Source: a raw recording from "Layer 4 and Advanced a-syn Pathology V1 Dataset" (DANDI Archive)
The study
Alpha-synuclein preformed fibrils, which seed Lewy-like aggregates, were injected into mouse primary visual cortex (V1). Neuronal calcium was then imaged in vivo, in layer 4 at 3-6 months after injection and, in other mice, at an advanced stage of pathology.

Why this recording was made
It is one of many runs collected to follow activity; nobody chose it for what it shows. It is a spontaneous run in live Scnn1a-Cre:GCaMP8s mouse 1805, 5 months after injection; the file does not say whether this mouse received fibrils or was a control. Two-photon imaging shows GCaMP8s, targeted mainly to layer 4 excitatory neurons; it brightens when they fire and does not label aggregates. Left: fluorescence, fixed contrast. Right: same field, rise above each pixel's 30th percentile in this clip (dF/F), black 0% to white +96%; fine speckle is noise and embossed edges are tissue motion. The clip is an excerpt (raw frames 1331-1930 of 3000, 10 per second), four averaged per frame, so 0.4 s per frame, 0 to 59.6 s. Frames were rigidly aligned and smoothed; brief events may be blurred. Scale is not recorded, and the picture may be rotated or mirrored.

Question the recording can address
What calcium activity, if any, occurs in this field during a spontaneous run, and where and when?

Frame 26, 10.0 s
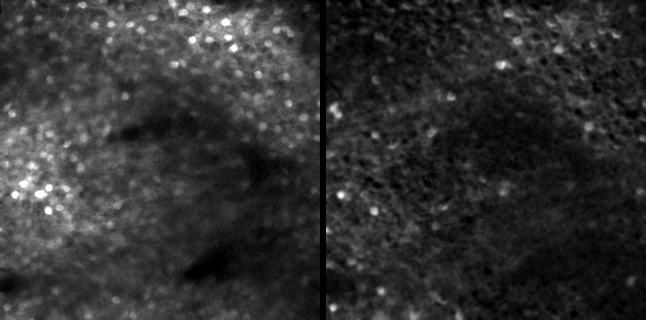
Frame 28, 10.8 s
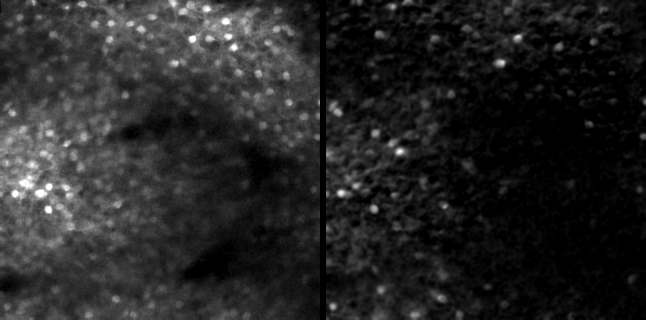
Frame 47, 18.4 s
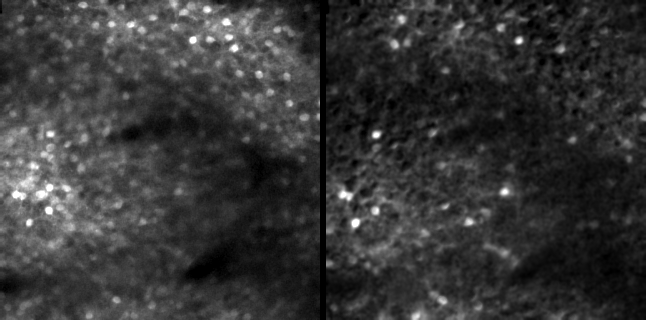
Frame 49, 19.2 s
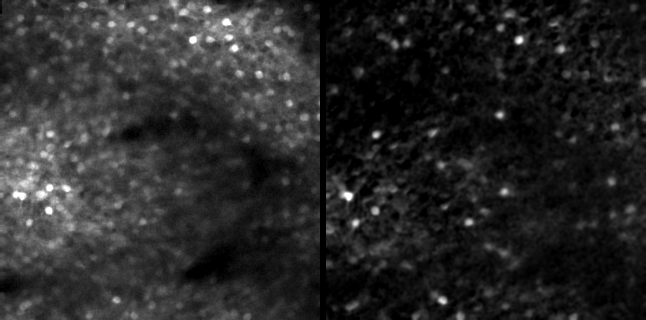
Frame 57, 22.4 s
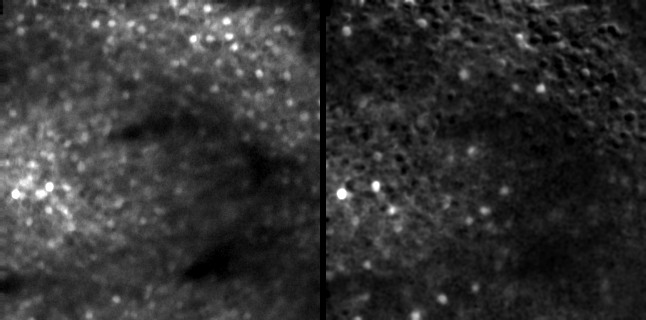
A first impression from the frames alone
Broad neuropil excitation may recur about every 8 s, a possible infra-slow rhythm. The notes describe each broad rise separately. Together, rises at about 10, 18.4-18.8, 26, 33.6-34, 42-42.8, 50-50.8 and 58.4-58.8 s are almost evenly spaced at about 8 s, with lows between several of them. Slow arousal fluctuation, cortical state change and vasomotion are all known in mouse cortex near 0.1 Hz, and each could modulate shared excitation or, for vasomotion, light absorption and focus. Two cautions apply. I picked these rises after the fact, and others (22.8, 38.8, 45.6, 52-52.4 s) do not fit. Some rises on the 8 s grid (26, 42 s) coincide with tissue movement.

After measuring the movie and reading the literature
Broad brightenings real; 8-second rhythm not shown
Much of the imaged patch of mouse visual cortex brightens and dims together several times in a minute, but the timing is irregular, and the suggested 8-second rhythm appears only when some of the bumps are chosen and others left out.

What could not be tested comes first: only one minute of a 300 s run was available, with no pupil, running or usable vessel width.

The suggestion was that broad neuropil brightening in this layer 4 field returns about every 8 s. The brightenings are there. The soma-masked neuropil trace varies by 6.8%, and distant regions move together (median r 0.75). Of seven listed times, five reach the top tenth of the trace and five show a mean field rise over neighbouring frames; 50.4 and 58.6 s do not. Omitted rises at 22.6, 38.8 and 52 s are as large.

A rhythm is not shown. Power at 0.10-0.15 Hz is unremarkable in 0 of 6 movies significant, 0 of 16 regions significant. That test is conservative: 0 of 166 somata were significant where about 8 were expected by chance. Measures without it agree: an 8.1 s wave explains 2.3% of variance, blindly detected peaks are irregular (interval CV 0.53) with no preferred 8 s phase, and the autocorrelation at 6-10 s is not positive beyond 0.01. Added to the real trace, an 8.5% wave is always found, a wave of one SD in 75% of phases and half an SD in 12%. A strong steady rhythm is unlikely in this minute; a weak or pulsatile one is not excluded. My grid-fitting tests failed their control and are withdrawn.

Some results lean the other way. The chosen windows rank first of 29 shifts of their pattern, as selection would give. Somata in excess of their surround have a nominal 0.133 Hz bin (p 0.015, band p 0.062), but this follows image sharpness (r 0.96) and not neuropil (-0.19).

Could processing produce it? Averaging four frames and rigid alignment would not create an 8 s cycle. Raw sampling at 10 Hz could in principle alias heartbeat to slow frequencies (inference, untested). The percentile baseline scales the right panel only; I used the left panel, where the black level is estimated. A 60 s excerpt makes a few uneven bumps look spaced.

The cause of the irregular rises is open. Active-cell count tracks them weakly (r 0.25); near-proportional change at all brightnesses leaves optical and axial-motion causes possible, and the 45.6 s rise accompanies a visible change in sharpness. Coherent neuropil is already described in mouse V1 (PMC5519560), so nothing established here is new. The record names no rhythm, no source paper was found, and injection status is unknown. I put selection on an aperiodic signal at about 88%.

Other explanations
1. True neural rhythm near 0.12 Hz, linked to arousal or cortical state: about 5%. For: the band is known, power is low. Against: 0 of 6 movies, 0 of 16 regions. No pupil or running data.
2. Rhythmic vasomotion changing absorption or focus: about 3%. Vessel width is untested: my shadow-area measure follows brightness by construction (r -0.96).
3. Rhythmic motion or focus: about 2%. In the main movie band p is 0.71 for motion, 0.23 for sharpness, 0.29 for similarity.
4. Other or mixed: about 2%.
Separate question, cause of the irregular rises (not exclusive):
- Tissue motion or focus makes part of them: likely for 45.6 s (similarity 0.841 against about 0.95), possible for 26 s (strongest lower right). Overall r with motion -0.07, displacement -0.09, similarity -0.19, sharpness -0.54; added diffuse signal would also lower sharpness.
- Laser or detector gain: not alone, since maps and regional SD (6.5-10.1%) are uneven.
- Summed soma firing: r 0.25 with active count; 3, 7, 3, 2, 4, 10, 4 active at the seven times against median 4.

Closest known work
Nearest opened: PMC5519560 (passages). Mouse V1 layer 2/3 neuropil calcium is highly coherent over at least 200 um, more than cells, and depends on brain state. Same: shared neuropil signal weakly tied to somata. Differs: layer 2/3, visual stimulation, OGB/GCaMP6s, no 8 s rhythm in the passages read. Left as new here: nothing established.
PMC8643497 (opened, passages): fibril-seeded mice show more spontaneous activity and synchrony in somatosensory layer 2/3. Different area and layer; slow fluctuations were subtracted.
PMC12361817 (not opened): resting activity at vasomotion frequencies 0.05-0.25 Hz in awake mice, by laser speckle.
PMC11023696 (not opened): vessel-shadow vasomotion entrained by a 0.25 Hz visual stimulus.
PMC6458908 (not opened): infra-slow spiking and arousal in mouse prefrontal cortex.

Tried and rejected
- Grid-fitting against phase-randomised and AR(1) traces: withdrawn as uninformative.
- Soma test, 0 of 166: conservative, little weight.
- Vessel-shadow area: follows brightness by construction.
- Removing the 27-32 s dip: no 0.12 Hz peak appeared.
- Peaks at 0.40 Hz in rec_16239328 and 0.25 Hz in rec_16238855 (familywise p about 0.02 each among six movies): off the claimed frequency, not pursued.
- Soma-excess 0.133 Hz bin (p 0.015): tracks sharpness, r 0.96, so focus or blur cannot be separated from firing.

